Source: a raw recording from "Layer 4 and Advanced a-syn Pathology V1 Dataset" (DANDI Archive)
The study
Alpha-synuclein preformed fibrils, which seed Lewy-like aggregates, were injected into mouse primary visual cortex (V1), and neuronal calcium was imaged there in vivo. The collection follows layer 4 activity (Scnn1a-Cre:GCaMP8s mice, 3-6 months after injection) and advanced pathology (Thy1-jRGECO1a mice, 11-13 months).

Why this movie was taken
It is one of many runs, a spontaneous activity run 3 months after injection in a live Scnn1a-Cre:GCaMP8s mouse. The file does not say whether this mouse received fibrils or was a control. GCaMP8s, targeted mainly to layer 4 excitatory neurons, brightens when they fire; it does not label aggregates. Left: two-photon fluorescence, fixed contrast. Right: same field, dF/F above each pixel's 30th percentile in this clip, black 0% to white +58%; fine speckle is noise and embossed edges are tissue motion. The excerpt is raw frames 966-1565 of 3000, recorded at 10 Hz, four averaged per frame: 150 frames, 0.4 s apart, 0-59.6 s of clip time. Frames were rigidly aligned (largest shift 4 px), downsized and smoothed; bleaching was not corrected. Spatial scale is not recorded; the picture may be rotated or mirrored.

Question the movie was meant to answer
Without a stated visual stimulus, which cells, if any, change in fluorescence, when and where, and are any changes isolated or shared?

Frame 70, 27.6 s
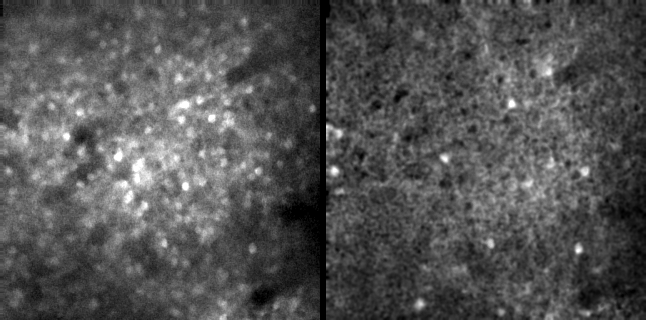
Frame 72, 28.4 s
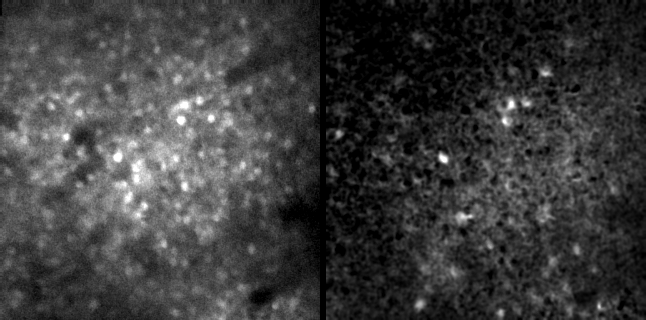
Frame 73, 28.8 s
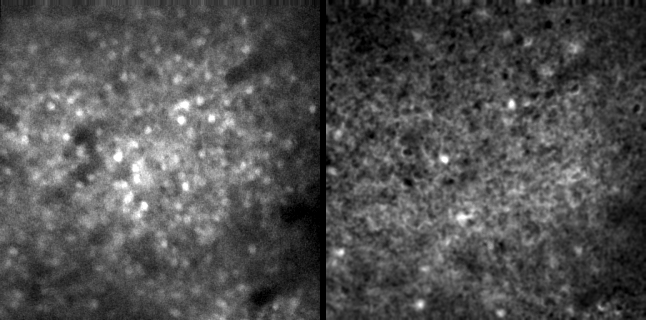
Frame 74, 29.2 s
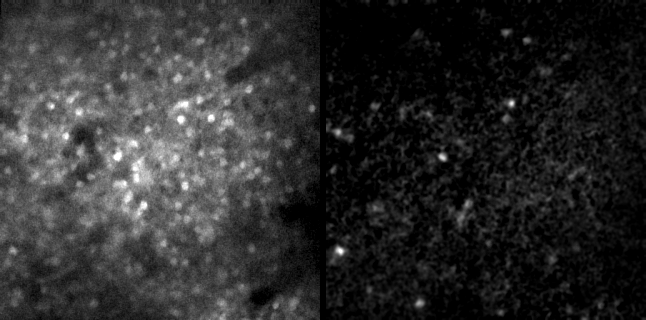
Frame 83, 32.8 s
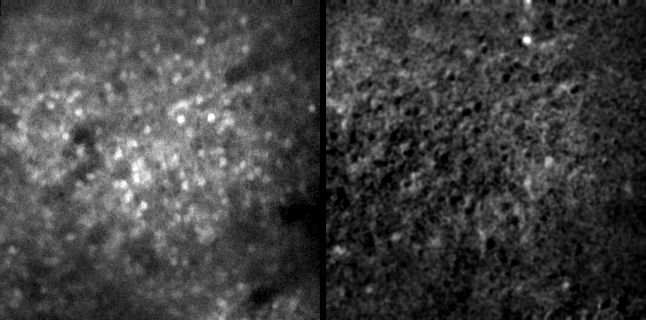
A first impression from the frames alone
The local trio comes back in new pairings about 10 and 16 s after its first bout. Seen: the lead cell is up at 25.2 s, lead and side neighbour at 27.2 s, and all three at 28.4 s. Somata at the same positions return later: side neighbour and lower cell weakly at 38.8 s, then side neighbour and lead cell clearly at 44.0 s. The side neighbour's position also flares alone at 4.8 and 18.4 s. This corrects the summary, which said the group was seen once. Inference: overlap that recurs with changing order and membership suggests a loose local ensemble with shared input or recurrent excitation, not a fixed sequence. Chance overlap of three often-active cells, and neuropil contamination in 38.8-44.0 s, remain rivals.

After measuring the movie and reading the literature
Three neighbouring neurons' repeat pairing looks like coincidence
Three neighbouring neurons in mouse visual cortex brightened together once, and two of them brightened together again 16 seconds later, but overlaps this large arise often by chance, so one minute of film gives no good evidence of a special local circuit.

Tests that came out against the reading, or could not be run, first. The run's other 2,400 raw frames are not available, the trio is in none of the registered movies, and photostimulation is impossible here. So cause is untested. What can be tested does not support a local ensemble.

Seen: the lead cell is up at 25.2-30.4 s, its side neighbour joins at 27.2 s and the lower cell at 28.0 s. The side cell flares alone at 4.8 and 18.4 s, begins a long bout near 38 s, and is joined by lead at 43.6-45.2 s. Their peaks are 15 px apart, so they are two cells. The 38.8 s side-lower pairing is weak and fades under full background subtraction. One of two claimed returns is therefore firm.

Chance covers this. None of three pairs passes a shift test in the unclipped panel (p 0.10-0.24). Two multi-cell episodes occurred where 1.94 were expected. Five of 48 neighbour triplets repeat like this one, and shuffling cell positions gives 3.0 (p 0.20). Across the field 13 of 162 cells were up in both bouts, against 11.9 expected.

Evidence the other way: the three-way overlap is nominally rare (p 0.02), but the trio was chosen for it and the test is lenient (13% false positives). The left panel gives stronger correlations, though it clips the lower cell. Neighbour triplets recur more than distant ones here and in two of five other movies, one only marginally. The test would find a coupling of 0.6 but usually miss 0.4, so a weak tie is possible.

Could processing have made it? Averaging four raw frames hides order below 0.4 s and widens overlap. One minute of a five-minute run holds only two lead bouts. Left-panel clipping distorts the lower cell. Uncorrected neuropil lifts trio correlations to 0.64-0.69, a known effect in V1. All three-way frames are also among the worst-matched images, so focus change is not excluded, although the somata are plainly bright.

A field-wide surge may have helped the second pairing: 38 ROIs at frame 111 against a shuffled limit of 26. It does not explain the first, lead does not track the population, and a stricter threshold moves the busiest frame elsewhere.

A fourth cell 47 px away follows lead better (r 0.67), but it was found afterwards and about 200 of 8,385 pairs do better.

The nearest paper opened describes spontaneous V1 ensembles in layer 2/3 using the same null. Nothing new is established. No source paper was found and this mouse's fibril status is unknown.

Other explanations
1. Local ensemble with shared input or recurrent excitation. For: the nominal triple-overlap p and left-panel correlations above; neighbour triplets recur more than far ones in this movie (0.104 vs 0.063; shifted mean 0.031, maximum of 30 shuffles 0.083). Against: pair tests null in the unclipped panel, position shuffle p 0.20, one three-cell bout, no consistent near-far difference elsewhere. Cause untested; photostimulation cannot be done here. About 10%.

2. Wider group of lead and the fourth cell, with side partly. For: lead-fourth r 0.67, shift p <0.01, partial r 0.68; 0 of 29 activity-matched far cells overlap as much; r 0.57 and 11 shared frames after dropping poorly matched frames. Against: found post hoc; overlap p is 0.053; about 200 of 8,385 pairs correlate better (97.6th percentile); two joint bouts; the test's false-positive rate is inflated. About 8%; could coexist with chance for the trio.

3. Motion, focus change or neuropil. Neuropil alone is excluded for lead and side at 44 s but likely for lower at 38.8 s. Lead and side are not one cell. Focus change remains open for the three-way overlap: no such frame survives removal of the worst-matched 15%, and lead-side falls to r 0.09 with 4 shared frames. Active-ROI count correlates with image match at -0.58, as motion or activity would each give. About 7% as the main cause.

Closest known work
PMC8376248 (opened, passages read), nearest: layer 2/3 of awake mouse V1; spontaneous ensembles, some stable and some transient, with pairs defined by circular-shift surrogates at 95%. Same: spontaneous V1 co-activity and the same kind of null. Differs: L2/3, 5-min sessions over weeks, many cells; the trio's pairs fail that kind of threshold in the unclipped panel. Nothing is left as established new; layer 4 and this mouse are only a different setting.

PMC5519560 (opened, passages read): V1 L2/3 neuropil is coherent to at least 200 um; correction lowers noise correlations from about 0.15-0.3 to about 0.05. Same: trio correlations fall on correction. Differs: L2/3, gratings.

PMC8643497 (opened, passages read): striatal fibril seeding, S1 L2/3, 9 months; pair correlations raised during whisking, not when stationary. Differs: area, layer, age; injection of mouse 1151 unknown.

Abstract only: PMC6737089 (L4 and L2/3 of auditory cortex), PMC5911487 (single-cell stimulation in V1).

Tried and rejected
Bleed-through between lead and side: rejected by separate peaks and side-only flares. Dark-centred ring in lower at frames 71-72: left-panel display clipping. Registering the same-mouse grating movie with rotation and mirroring: failed, positive control passed. Same cells recurring across the field in both bouts: 13 of 162 against 11.9 expected. Neighbours of lead recurring together: 2 of 17 active cells within 60 px, 1.4 expected (the 17 include neither lead itself nor cells inactive throughout). The z>6 triple p-value printed in a check is not used, since observed overlap there is 0. Lead-fourth is not used as the positive control because it was found post hoc; injected coupling is used instead. Recruitment order below 0.4 s cannot be resolved.

